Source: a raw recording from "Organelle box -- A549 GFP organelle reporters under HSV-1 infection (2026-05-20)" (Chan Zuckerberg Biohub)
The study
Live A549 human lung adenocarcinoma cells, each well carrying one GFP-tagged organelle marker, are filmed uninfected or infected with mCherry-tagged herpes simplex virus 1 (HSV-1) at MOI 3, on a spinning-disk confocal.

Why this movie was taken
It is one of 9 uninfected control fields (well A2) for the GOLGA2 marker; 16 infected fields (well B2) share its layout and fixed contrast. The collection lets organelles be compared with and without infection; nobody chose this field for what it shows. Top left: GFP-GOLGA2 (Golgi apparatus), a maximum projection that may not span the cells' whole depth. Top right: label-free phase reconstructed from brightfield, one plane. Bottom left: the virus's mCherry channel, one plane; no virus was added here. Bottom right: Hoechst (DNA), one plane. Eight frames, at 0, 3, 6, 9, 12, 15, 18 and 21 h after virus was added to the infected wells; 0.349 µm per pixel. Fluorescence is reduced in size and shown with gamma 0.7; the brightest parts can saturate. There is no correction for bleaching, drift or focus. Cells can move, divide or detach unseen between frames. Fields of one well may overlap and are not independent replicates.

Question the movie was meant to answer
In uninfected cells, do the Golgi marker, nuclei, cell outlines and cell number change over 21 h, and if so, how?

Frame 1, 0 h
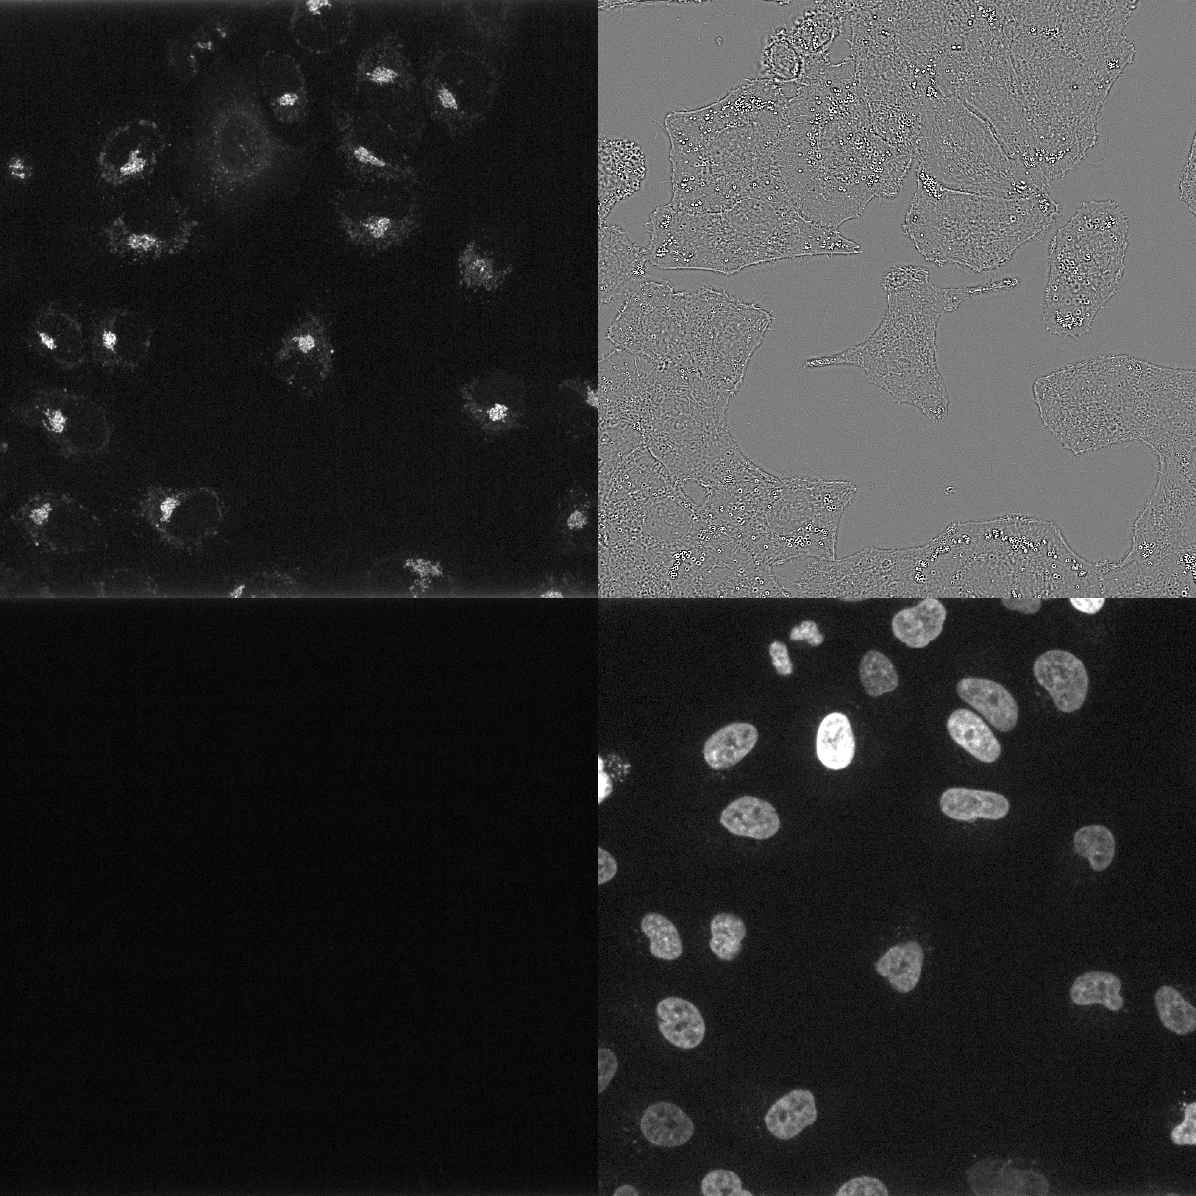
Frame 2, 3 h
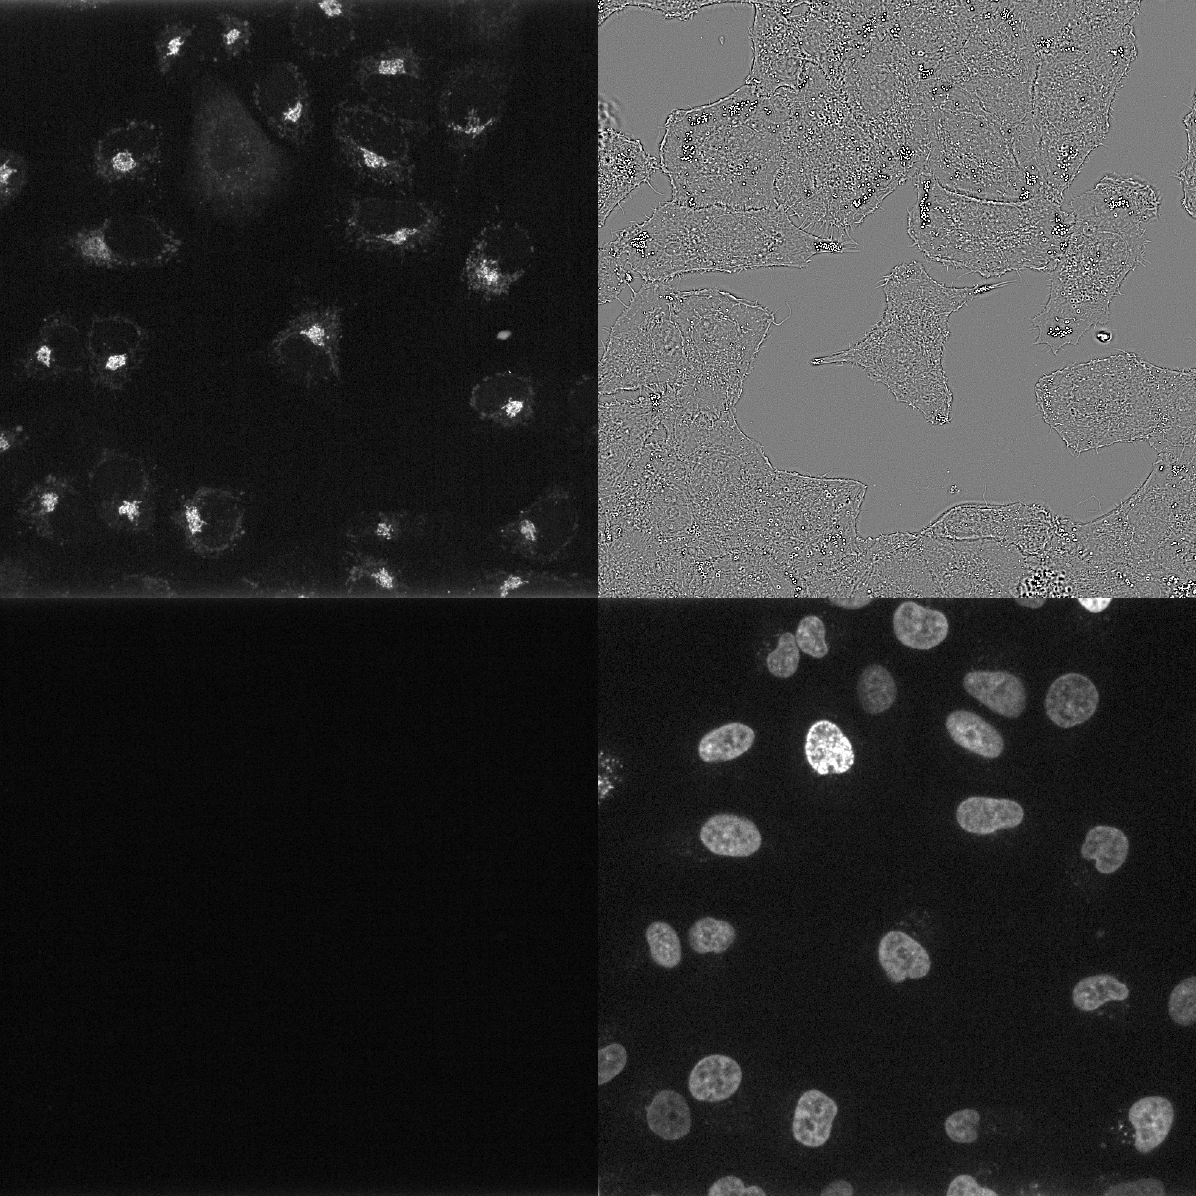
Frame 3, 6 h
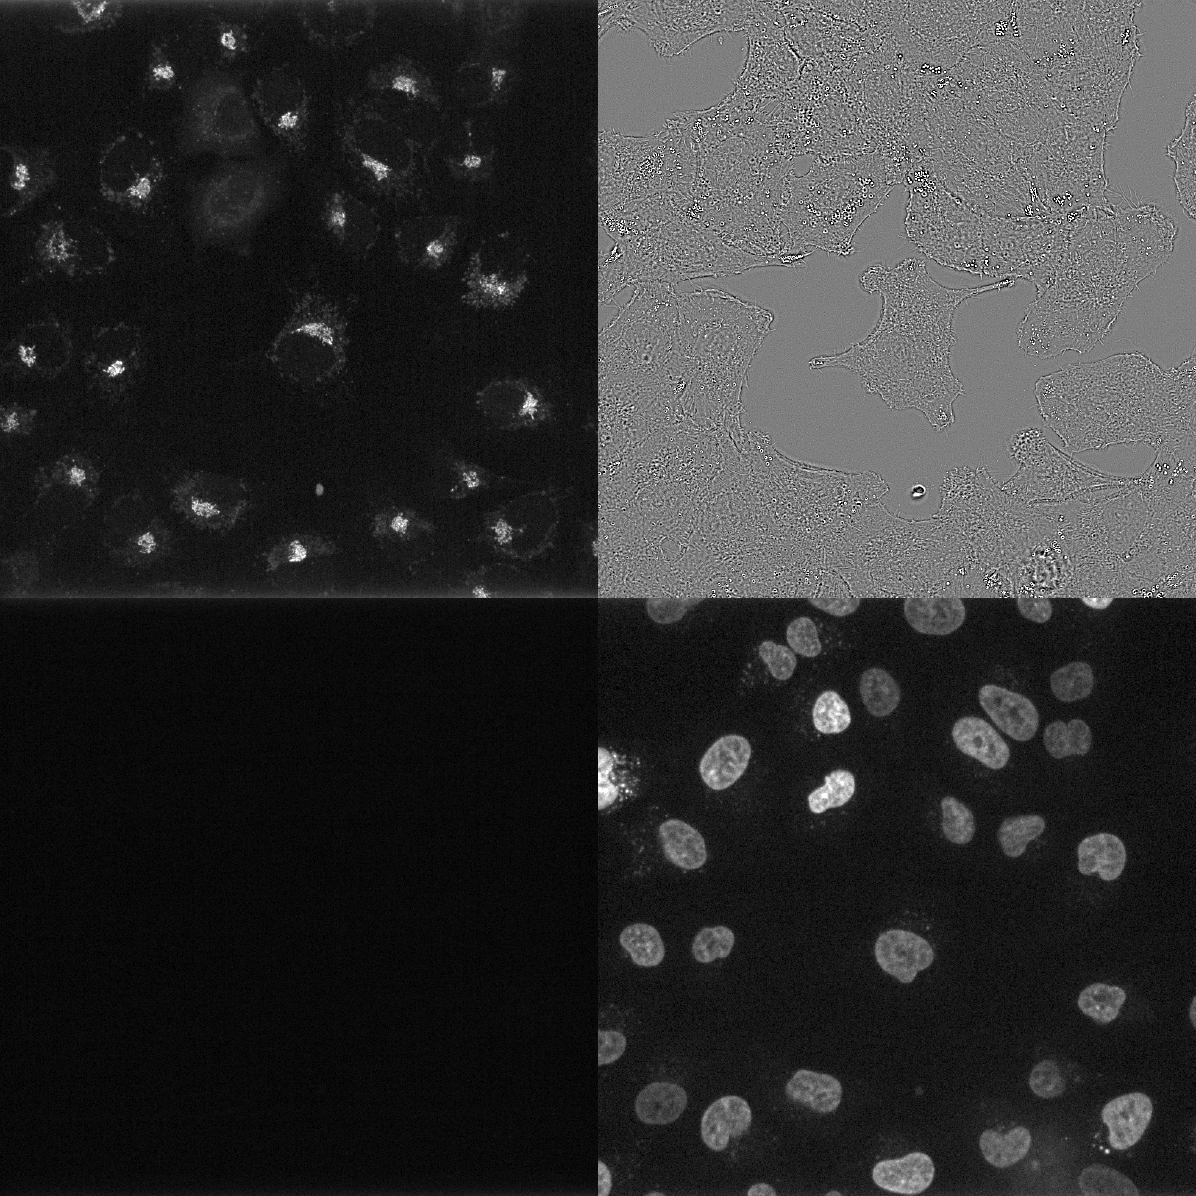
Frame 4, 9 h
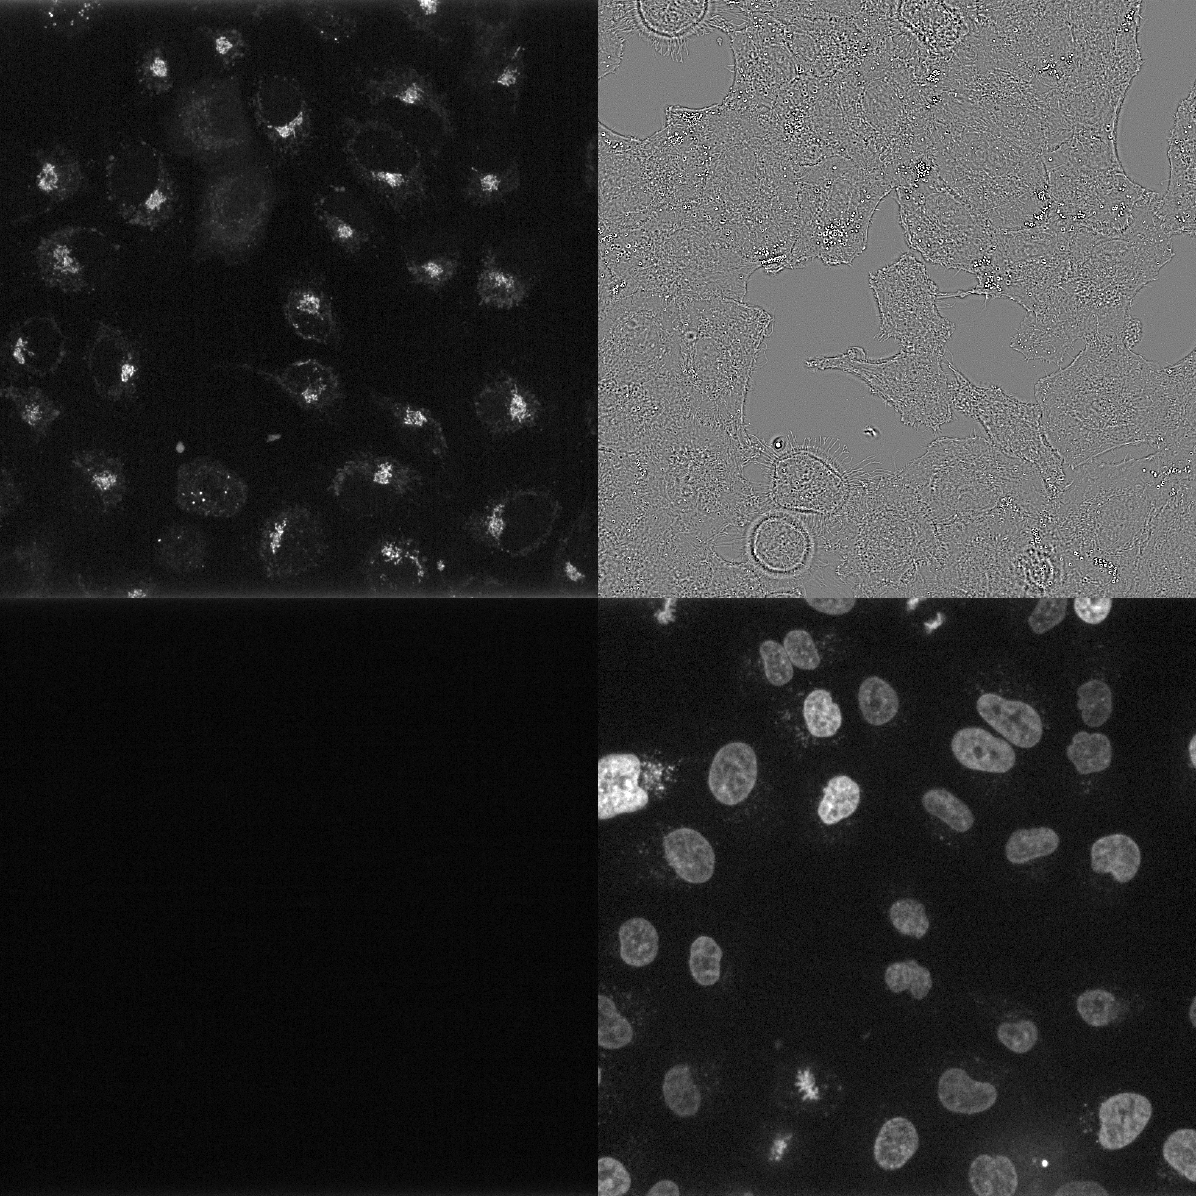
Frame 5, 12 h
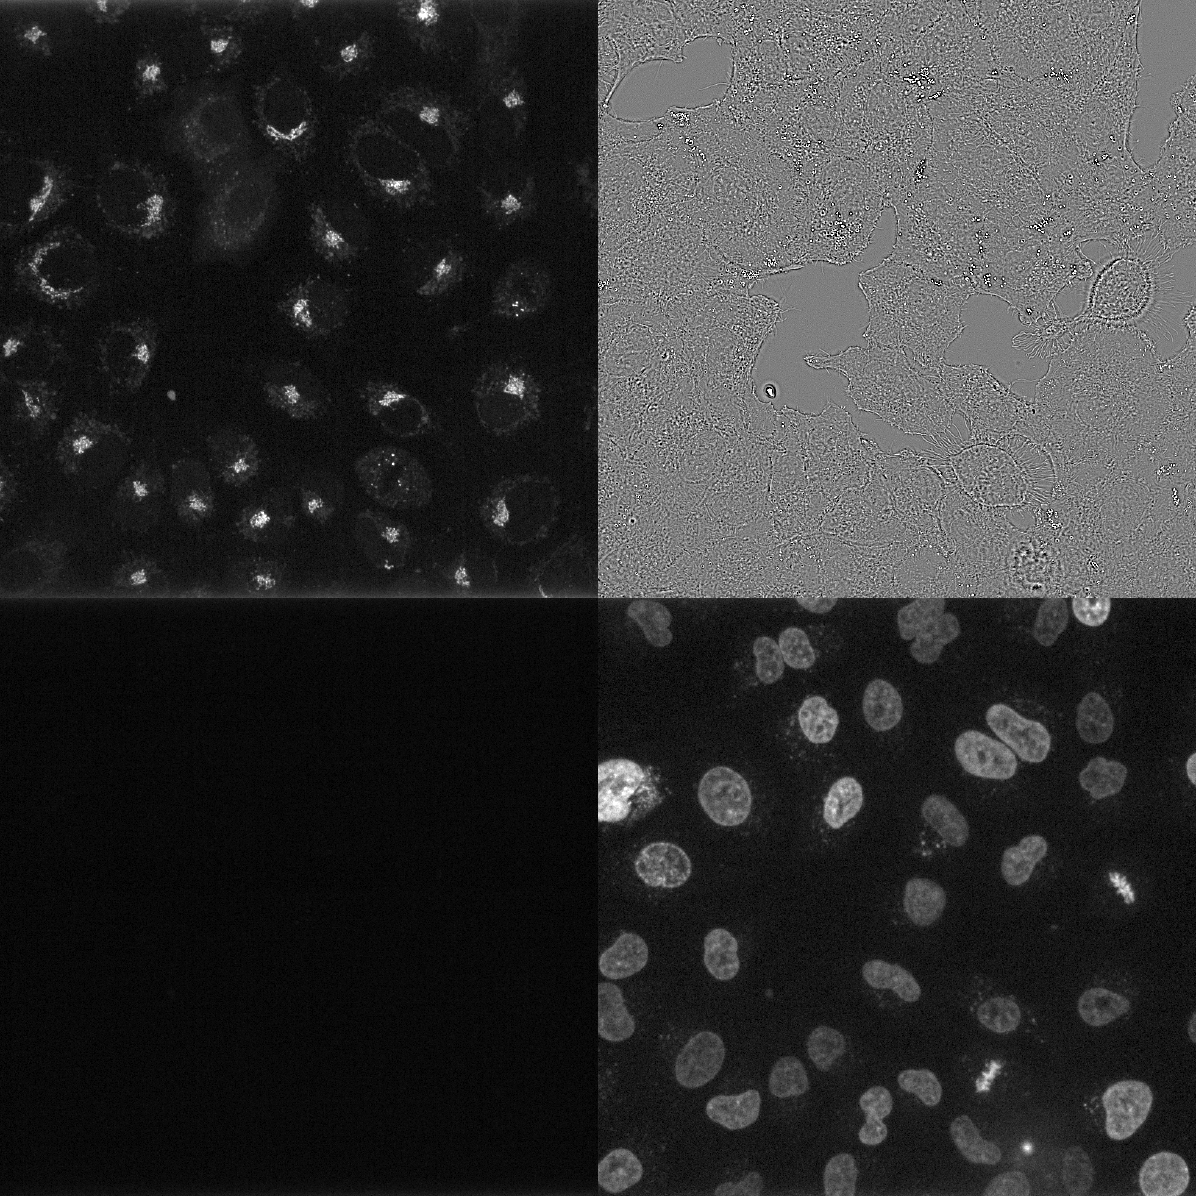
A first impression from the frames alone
A lineage without a GOLGA2 cluster and with Hoechst-bright chromatin passes both traits through a division. Seen: the cell has diffuse GOLGA2 and a very bright nucleus at 0 h, coarsely clumped chromatin at 3 h, and two bright daughters at 6 h. Neither daughter shows a cluster through 21 h, at least 15 h after division, while other daughters in the field rebuild clusters within one 3 h interval. The cut-off top-edge cell pairs the same two traits but shows no division. Inference: this is a stable, heritable state rather than a mitotic stage. Lost or mistargeted tag, silenced expression with only background signal, or a truly altered Golgi combined with weak Hoechst efflux would all fit. The link between the two traits is the unexplained part, because a tagging fault alone does not predict bright Hoechst.

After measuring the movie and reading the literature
Missing Golgi spot is inherited; bright DNA uncertain
In this Golgi-reporter line some cells never show the tagged Golgi spot and all eight daughters of four such cells lacked it too, most likely because the tag is not working; brighter DNA-dye staining goes with it in about two thirds of these cell families, but not in the one family whose division was seen in another field.

The decisive tests, an independent Golgi stain, tag genotype, efflux block and a second well, could not be run. The field-by-field test of the Hoechst link came out mixed. What follows separates what is seen from what is inferred.

A few cells in this Golgi-reporter culture lack the bright perinuclear GOLGA2 spot of their neighbours. The cell singled out by the first reader is one: at 0 h its nucleus is at least 2.75 times as Hoechst-bright as the field's clustered cells, at 3 h it is entering mitosis, and by 6 h it has two daughters, each about 2.5 times as bright. Neither forms a cluster through 21 h. The observation holds, except that clumped chromatin is mitotic and not an inherited trait.

The missing cluster is a lasting family trait. Four of four cluster-less mothers seen to divide gave cluster-less daughters: eight of eight score 0.05-0.09 at 21 h, whereas four of four daughters of clustered telophase cells score 0.46-0.68 within 3 h. Six of the eight were followed for 15-18 h; the A_2_4 pair for one frame. Mitotic dispersal does not explain this. A projection that misses depth might hide a cluster once, but hardly in whole families at every frame.

The Hoechst link is a tendency. At 0 h, 8 of 12 cluster-less lineages but 6 of 69 clustered nuclei exceed 1.5 times the clustered median; without the cells that suggested the idea, 6 of 10 against 5 of 53 (permutation p = 0.005). Against it: four lineages are ordinary or dim, including the A_2_4 one that divides; the two fields other than A_2_2 give 3 of 7 against 3 of 44, with rank test p = 0.25; integrated Hoechst is not raised clearly there (p = 0.11); an infected-well field at 0 h shows no pairing. A_2_2 overlaps the main field and contains the same main lineage, which I counted once. Hoechst is a single plane, and a clustered control drifts from 1.1 to 1.9 times.

I infer reporter-negative or tag-defective cells in a mixed line, with the Golgi intact but unlabelled, and perhaps a family difference in dye retention or ploidy. Raised diffuse GFP suggests mistargeted tag or autofluorescence rather than plain absence. The nearest paper, PMC5113006, shows A549 cells differ in Hoechst retention but that both classes re-form from single cells; PMC11037917 describes mixed alleles and silencing in tagged populations. Only the partial pairing is left as new, and in one well. Practically, score reporter-negative cells separately before reading diffuse GOLGA2 as infection damage.

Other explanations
1. Mitotic or post-mitotic Golgi dispersal: rejected for the lasting loss (6 of 8 daughters followed 15-18 h; clustered daughters 4 of 4 rebuilt by 3 h). The A_2_4 pair, seen for one frame, would not exclude it by itself, though its mother had no cluster for 15 h. <3%.
2. Hoechst leaking into GFP: in the mother at 3 h, pixel correlation -0.09 and nuclear GFP no brighter than the surround (one nucleus tested). <3%.
3. Projection, focus, plane or saturation: the GFP projection may miss depth and could hide one cluster in one frame, but is unlikely to hide it in whole families at every frame while neighbours show it. Hoechst is one plane: a clustered control sister drifts from 1.1x to 1.9x, so single brightness values are weak. ~15% as main cause of the Hoechst difference.
4. Higher DNA content: the main mother was about to divide, so part of its 3x is 4N; daughters still have 2.0-2.3x integrated Hoechst against 0.6-0.8x for one clustered sister pair. Lineage ploidy not excluded. ~25%.
5. Chance pairing of Hoechst and missing cluster: 10 independent units, one well, list made by eye with Hoechst visible, mixed field-wise tests. ~25%.
6. Truly altered or absent GM130/Golgi: no second marker; GM130-knockout RPE-1 cells keep perinuclear, stacked, mildly fragmented Golgi, so not distinguishable here. ~7%.
7. Contaminating parental or foreign cells: a variant of the best explanation; untested.

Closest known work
Nearest: PMC5113006 (opened): A549 cells vary in Hoechst staining through ABCG2 activity and DNA content; side population 2-20%; single-cell clones re-formed both dye classes by 30 days. Same: cell line and Hoechst heterogeneity. Differs: flow cytometry, no reporter, no lineages; its interconversion speaks against a fixed genetic dye state, over weeks rather than 21 h.
PMC11037917 (opened passages): split-mNeonGreen edited populations hold WT, indel and tagged alleles and are enriched by FACS; random integrations are heterogeneous and prone to silencing. Same: a recognised origin of reporter-negative cells. Differs: iPSCs, no Hoechst link.
PMC6464164 (opened): GM130-knockout RPE-1 cells proliferate with a mildly fragmented perinuclear Golgi. Differs: engineered knockout.
Abstracts only: PMC2234429, PMC6000669; PMC11468280, PMC6123973.
Left as new: only the partial pairing of reporter loss with Hoechst brightness in one well; no paper pairing them was found in a limited search.

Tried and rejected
Per-frame pooled tests were significant in A_2_2 throughout, in A_2_4 only at 15 and 21 h, never in A_2_5; frames and sisters are not independent, so replaced by one value per lineage at 0 h (clustered nuclei are still counted singly). Automatic low-score calls included telophase and edge cells and a clustered cell whose ring missed its Golgi; removed by eye, not blind to Hoechst. A_2_1 / A_2_2 overlap found by registration (correlation 0.96) and duplicates dropped; other pairs, including different wells, give 0.51-0.79, treated as chance, so small overlaps are not excluded. Two further attempted clustered controls (A_2_1 at 9-12 h, A_2_2 at 15-18 h) could not be matched reliably to both sisters and are not counted. B_2_10 used at 0 h only, because clusters disperse there later.

